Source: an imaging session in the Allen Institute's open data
# What holds VIP cells down, and what lets them go: one permissive image and a division by depth

Eight familiar photographs were flashed at a mouse for an hour. Seven of them kept the VIP interneurons of its visual cortex nearly quiet. Under the eighth, the cells crept back over several seconds to more than three times that level, and in primary visual cortex they were about as active as when the screen was blank. Two-thirds of the cells, spread over two areas, singled out this same picture.

The cells agreed much less about the animal's own state. Those near the surface fired in collective bursts when there was nothing to see, and their responses to running were mixed. Those lying a little deeper were lifted by running almost without exception. In this mouse, VIP cells look like two overlapping populations under a common visual brake.

## The circuit and the experiment

VIP cells are inhibitory neurons named for the vasoactive intestinal peptide they make. Other work has shown that they inhibit somatostatin interneurons, which inhibit both pyramidal cells and the VIP cells themselves. Active VIP cells can therefore release pyramidal cells from inhibition. They are typically active during running, driven by faint gratings and suppressed by strong ones (Millman et al., 2020, eLife). In trained mice, familiar images suppress them, and their activity ramps up when an expected image is left out (Garrett et al., 2020, eLife).

Here a four-month-old male mouse, trained to report changes of image, watched the task without rewards for the first time. It had seen the pictures in 14 earlier sessions. Each appeared for 0.25 s every 0.75 s and repeated until another replaced it. There were 360 switches and 202 omitted flashes. Five minutes of steady grey came before and after, and ten repeats of a 30 s film ended the session. The mouse ran 15% of the time, in distinct bouts with long rests between them.

Calcium signals were followed about 11 times a second in 83 VIP cells, 22 in primary visual cortex (V1) and 61 in the neighbouring lateral area (LM). I call the 47 cells at depths of 75–150 µm "upper" and the 36 at 225–310 µm "lower". Activity is given as the percentage rise in fluorescence above a cell's quiet level (ΔF/F), and differences as percentage points. "Fast transients" are the sudden rises in that signal, which are less affected by the indicator's slow decay. Unless running is mentioned, the numbers for flashes and grey screen come from times when the mouse was still.

## One image loosens the brake

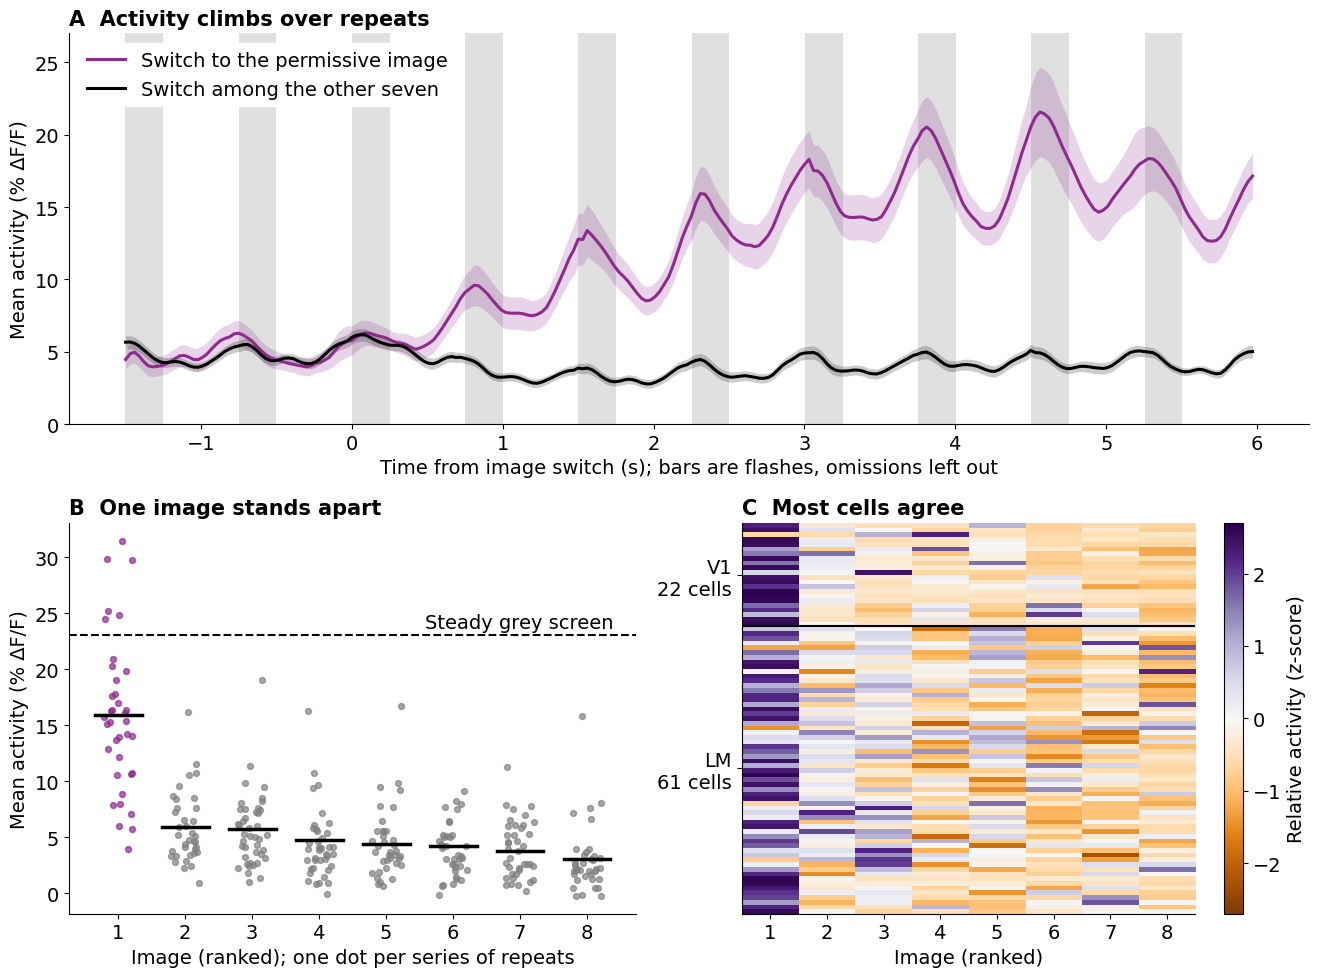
The basic pattern was the known one. Of the 83 cells, 62 followed the flash rhythm, and 56 of those peaked within 0.15 s of image onset. They climbed through the grey gap and fell once the picture arrived. Population activity averaged about 22% on a steady grey screen, but only 3.1–5.8% during repeats of seven of the images.

The remaining image, number 62 in the Institute's set, allowed 15.5% (panel B). I will call it the permissive image. In V1 it allowed 25%, against 27% on grey; in LM, 12% against 20%. It was the image with the highest activity for 55 cells, including 17 of the 22 in V1 (panel C). Cells that fluctuate together can agree by accident, but with image labels shuffled the most popular image typically collected only 27 cells (p = 0.004).

The effect held in both halves of the hour. It was not arousal: with a small, medium or large pupil, the permissive image gave 15–17% and the others 4–5%. The cells that gained most from it tended to be those that gained most from a blank screen (rank correlation about 0.7). Each of its flashes still cut their activity. Late in the gaps, though, fast transients in V1 reached over twice their grey-screen level, so a rebound or delayed excitation may add to the release.

The brake was not wholly uniform. In all, 71 cells distinguished among the images, and a single flash cycle of population activity identified the picture on 68% of held-out trials, where chance is 12.5%. Pupil size, gaze and running together did no better than chance.

The likely mechanism is inhibition that pools the activity of many local pyramidal cells, perhaps through somatostatin cells. A picture that drives this patch of cortex weakly would then release most of its VIP cells together. My guess is that the permissive image has little contrast in the part of the visual field these cells serve. The pictures were not available to check this.

## Release takes seconds, and a switch tightens the brake

The permissive image did not have its full effect at once (panel A). Activity was 7% after its first flash, 11% after the third and 16% after the fifth, three seconds in. Fast transients also tripled between the first flash and the sixth. When another picture took over, most of the gain was lost within three flashes.

Switches among the other seven images had a different effect. Seven cells were briefly excited in the first half second. Then, 0.9–1.6 s after the switch, 30 cells were significantly less active than during ordinary repeats and only one was more active. The population dipped by 1.6 points, about a third of its usual level. It stayed down through the third flash and had largely recovered by the sixth. For this unrewarded mouse, a change of picture mainly meant extra suppression of VIP cells.

Adaptation could explain both time courses. A fresh image would recruit unadapted pyramidal cells and therefore more inhibition. With repetition that drive weakens, and if it was weak to begin with it may fall too low to hold the VIP cells. Because VIP and somatostatin cells inhibit each other, a small advantage for the VIP side could then grow from one flash to the next. Neither pyramidal nor somatostatin cells were recorded, so this is an interpretation.

## An omission releases the cells, and the lower ones overshoot

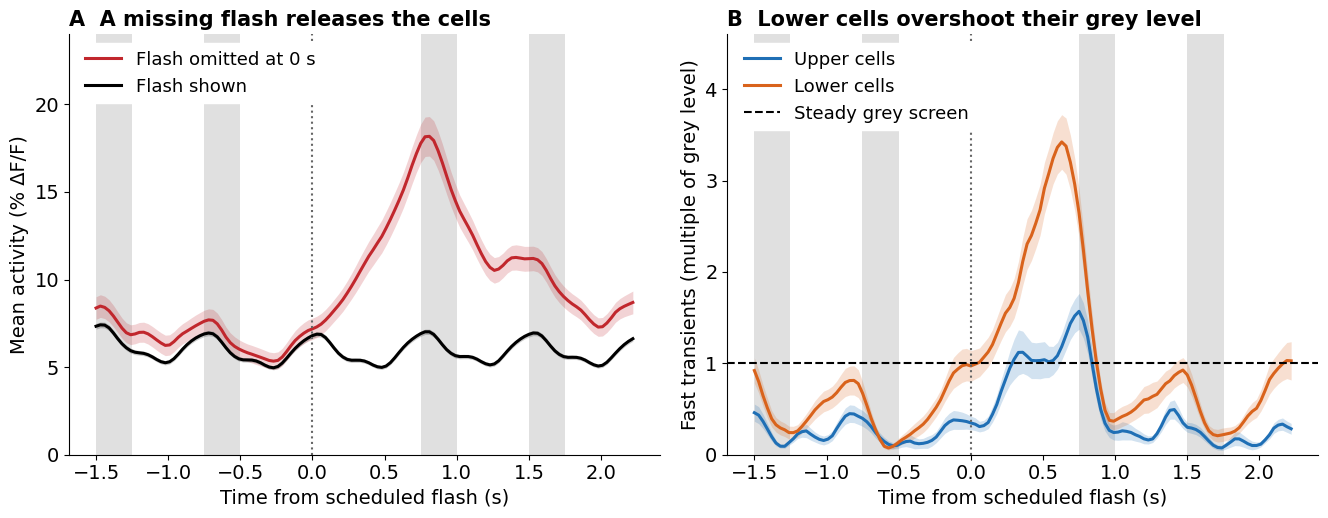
When a flash was left out, 69 of the 83 cells increased their activity and almost none decreased it. The population climbed to 18%, peaking 0.8 s after the missing onset, just as the next picture arrived (panel A). The rise appeared during both running and rest, and the pupil did not dilate.

Such a ramp is often read as a signal of violated expectation. Three observations here also fit plain recovery from suppression. The rise depended on the preceding picture, ranging from 4 to 16 points (p = 0.009). Cells with larger ramps tended to be those most raised by steady grey (rank correlation 0.6, or about 0.3 relative to each cell's own variability). And when the flashes ended for good, activity kept climbing, to about 50 points above its previous level 10–25 s later, with no detectable echo of the flash rhythm. A study of passive mice that found ramps even in naive animals likewise attributed them to recovery (Science Advances, 2026, PMC13496207).

Simple recovery does not explain everything. Fluorescence lags behind firing, and it was still climbing when the next picture cut it off. Late in the omission, the fast transients of upper cells had already reached their grey-screen level, and those of lower cells were at three times theirs (panel B). That measure favours sudden rises; fluorescence corrected for the indicator's lag puts the lower cells at 1.2–1.7 times their grey level. The surge after the last flash, a single event, also overshot the eventual grey level. A rebound from inhibition probably adds to the recovery, but with only one flash rhythm this session cannot rule out expectation.

## Running and the film divide the cells by depth

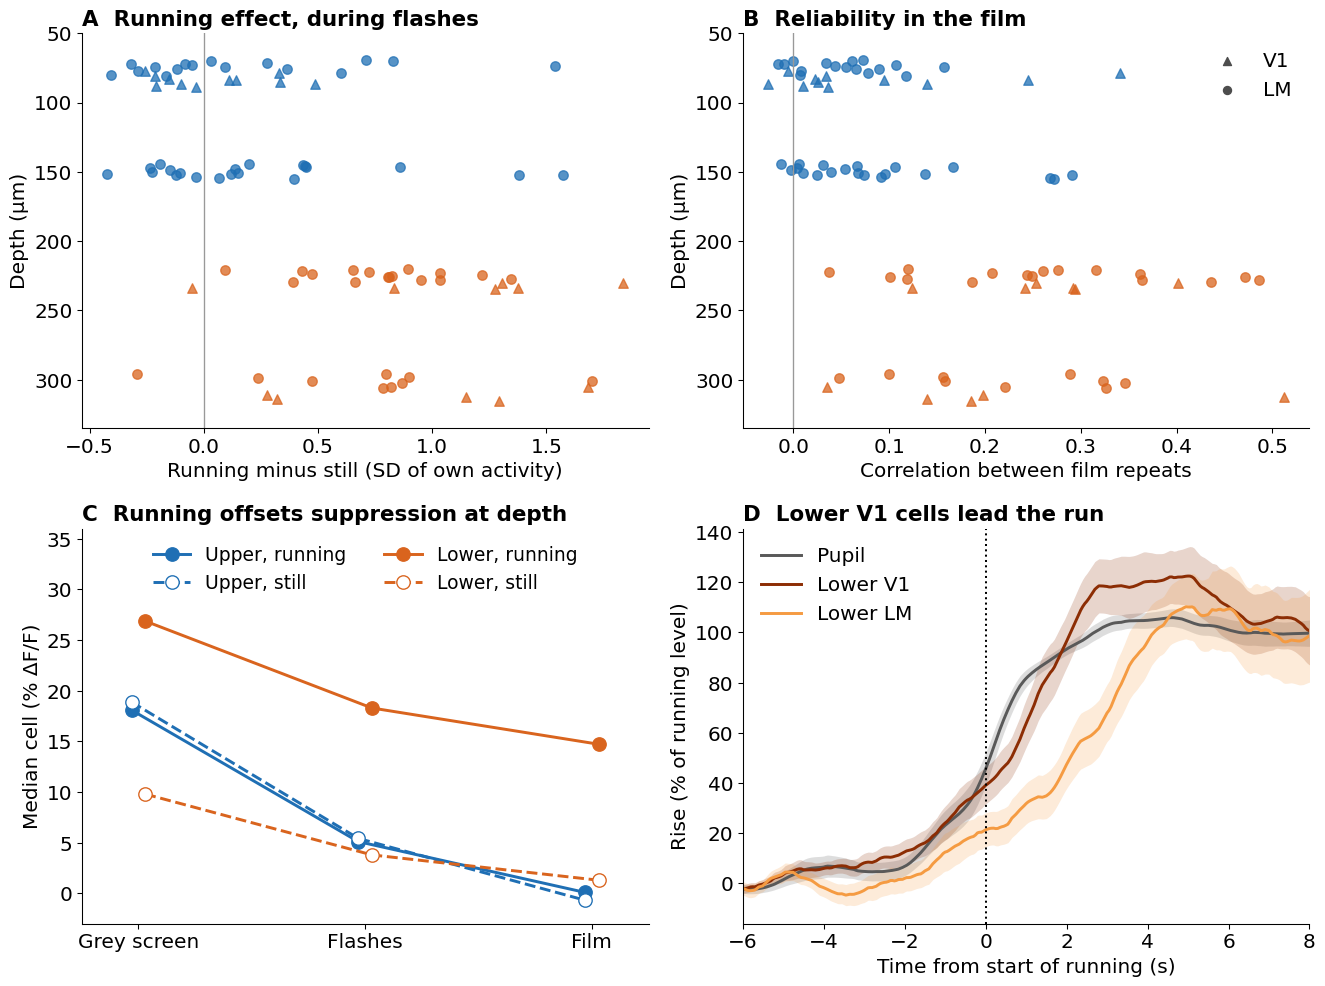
Running during the flashes significantly raised 33 of the 36 lower cells and lowered one. Among the 47 upper cells it raised 19 and lowered 17 (panel A). The median gain was 13 points in lower cells and 1 point in upper cells. Median gains were near zero in all three upper imaging planes and at least 10 points in all four lower ones, so the division appeared in both areas. It was not absolute: 12 upper cells gained more than 10 points.

Movement of the brain is unlikely to explain this. The division remained when only fast transients were counted, among cells whose resting brightness was stable, and among the brighter half of the cells (19 points against 3). It also appeared without locomotion. While the mouse sat still, lower cells followed its pupil (correlation 0.44) and upper cells did not (−0.15).

Upper cells were governed instead by the screen (panel C). During running, the median upper cell went from 18% on grey to 5% during flashes and to zero during the film. The film lowered 45 of the 47. The median lower cell went from 27% to 18% to 15%, but that decline is uncertain, because the mouse ran for only 84 s on grey and the group's fast transients actually rose 1.6-fold in the film. All 36 lower cells followed the film's content above chance, with a median correlation between repeats of 0.25, against 0.05 in upper cells (panel B). Allowing for running and pupil size barely changed that gap.

Different cell types may underlie the division, as may different inputs at each depth. In molecularly identified V1 neurons, most VIP types are more active during running, but a putative layer 1 type does the opposite. The related Sncg class, some of which also makes VIP, is almost uniformly suppressed by gratings (Bugeon et al., 2022, Nature). The upper group here could be a mixture rich in such cells, although their molecular identity is unknown. Either way, disinhibition during running through a busy scene would come mainly from the lower cells.

## Lower V1 cells start before the run does

Sixteen runs during the flashes followed at least 30 s of rest. In 15 of them, the 11 lower V1 cells were already more active in the last 1.5 s before the wheel turned (p = 0.001). Their average gain then was 12 points, about a quarter of the eventual rise, and it survived allowing for the image on the screen. Neither the lower LM cells nor the upper cells showed a reliable early rise.

The areas also differed once the run began (panel D). Lower V1 cells reached half their running level 0.6 s after the start, whereas lower LM cells took about 2 s. The pupil was halfway open at 0.1 s, though the indicator's lag adds to its apparent lead.

The early rise need not be a motor plan, and small movements of the face or body were not measured. The pupil began to widen almost 2 s before the run, and 91 dilations that led to no running also raised the lower cells, by 3 points. A shared arousal input is the simplest explanation, plausibly acetylcholine, which is known to excite VIP cells. LM's delay could mean that its cells need more of this input to escape visual suppression, but that is a guess resting on few cells.

## With nothing to see, upper cells burst together

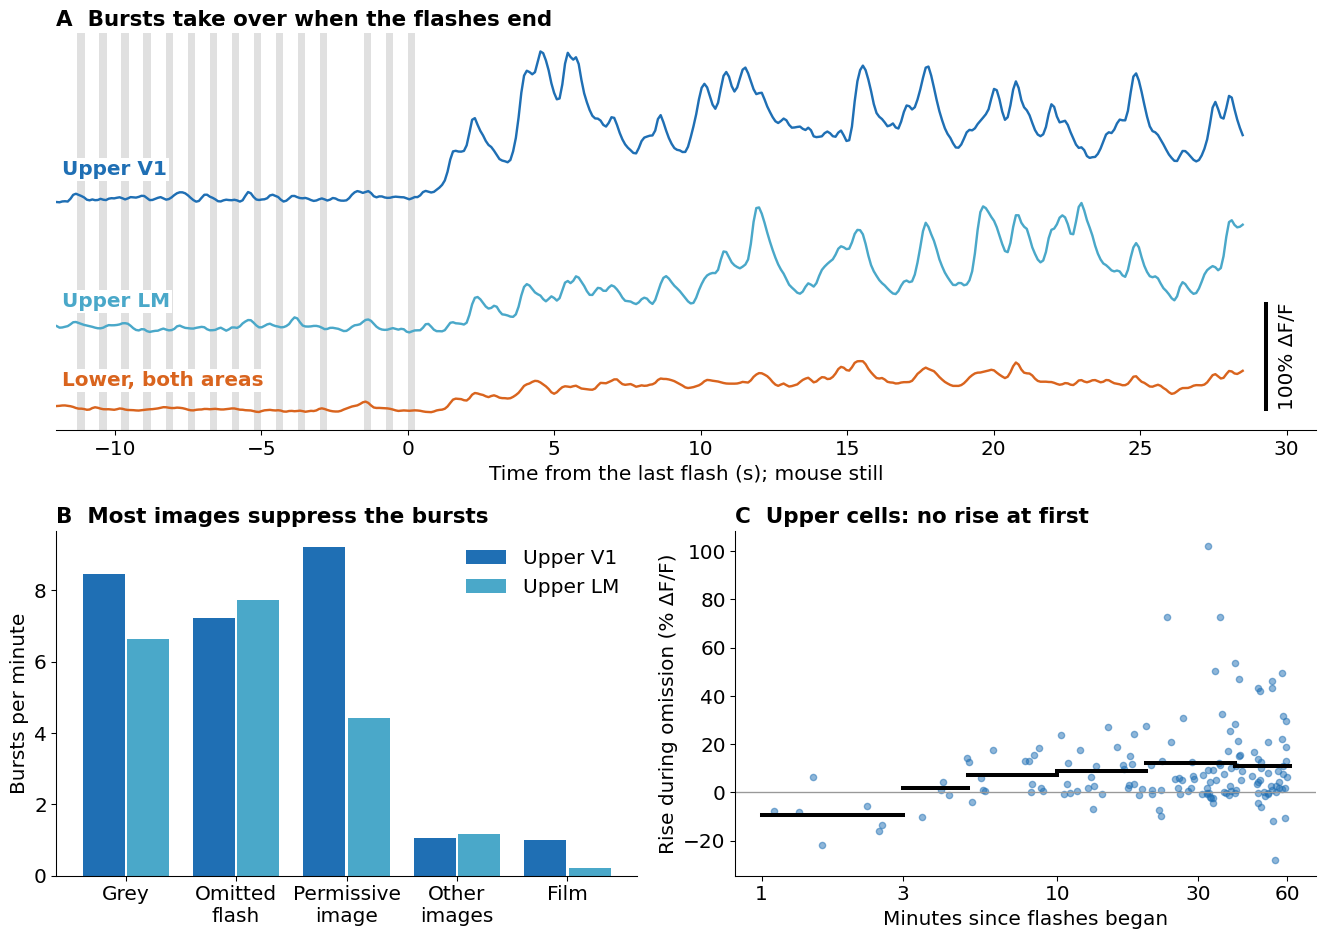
On the grey screen, upper cells produced collective bursts lasting just under a second (panel A). Counting peaks of at least 30 points in the group average, V1 had 60 bursts and LM had 47 in about seven minutes of stillness. Sliding each cell's activity independently in time left only about 22 and 2. The bursts were not moments of rising arousal: in 79 of the 107, the pupil had narrowed over the preceding second or two, as it had at 58% of ordinary moments.

Bursts were strongest locally but spread widely. Only 32% of those in V1 had a full-sized partner in LM within half a second, three times chance. Yet upper LM cells rose during 86% of V1 bursts, by 19 points on average against 48 in V1, and lower V1 cells rose by 9. Cells in different planes of the same area were twice as correlated as cells in different areas (0.16 against 0.08).

Visual input set how often bursts occurred (panel B). In V1 there were about 8 a minute on grey, 7 a minute in the 1.5 s following an omission and 9 under the permissive image. Under the other images or the film there was just one a minute. LM behaved similarly, though the permissive image released it less.

The same partnerships held with and without pictures. Pairs that fluctuated together on grey also did so around their average responses to flashes (correlation across pairs 0.63, at most 0.26 after shuffling cells within planes). Similar image preferences were a much weaker guide to which pairs fluctuated together on grey (0.19).

The pictures therefore seem to gate a pattern that arises without them. Shared excitation, local or from elsewhere, together with collective escape from somatostatin inhibition, could generate it. Intrinsic properties may help, since some superficial VIP cells fire bursts and rebound more than other VIP cells in slices (Communications Biology, 2022, PMC9008030).

## The first omissions drew no ramp from upper cells

The session record lists no earlier exposure to omitted flashes, so the first ones should have been the most surprising. Yet upper cells fell during six of the seven omissions that found the mouse still in the first three minutes, by 9 points on average across the seven (panel C). After the fifth minute they rose during 114 of 142, by 10 points on average. No later series of seven omissions came as low. Lower cells changed less, from a rise of 3 points to one of 9.

In those opening minutes, upper cells were also more active overall and produced a sharp peak about 0.65 s after each flash began. An omission let that peak decay without a ramp to replace it. The higher starting point, 19% against 6% later, accounts for most of the difference; the level reached, 9% against 17%, was not significantly lower. The change appeared both in cells that brightened and in cells that dimmed over the session, which argues against a focus artefact.

This is the most tentative finding, because it rests on seven trials noticed after the fact. It does not look like a surprise signal that habituates. The circuit may need minutes of flashing to settle into its cycle of suppression and recovery. Rapid learning of the rhythm is an alternative that this session cannot exclude.

## Exceptions and limits

Almost no cell ignored the screen. Only two showed no effect of flash timing, image identity, omissions or the film, and both were barely brighter than their background. One bright lower V1 cell reversed the general rule. It was about four times more active during flashes than on grey and had no omission ramp.

The active cells also seemed to change over the hour. Of 65 cells clearly raised by grey, 32 changed that response at least threefold between the first and last grey periods. But the changes followed each cell's resting brightness (rank correlation 0.64), so slow drift of focus is the likely cause. That drift makes comparisons between distant parts of the session, including the film and the grey screen, less secure than those among interleaved images, omissions and runs.

All of this comes from one mouse and one patch of each area, and the upper V1 cells come from a single plane. Within those limits, the session shows that the picture on the screen can set the activity of a whole VIP population over seconds, and that depth predicts which cells can be lifted out of that suppression by arousal.

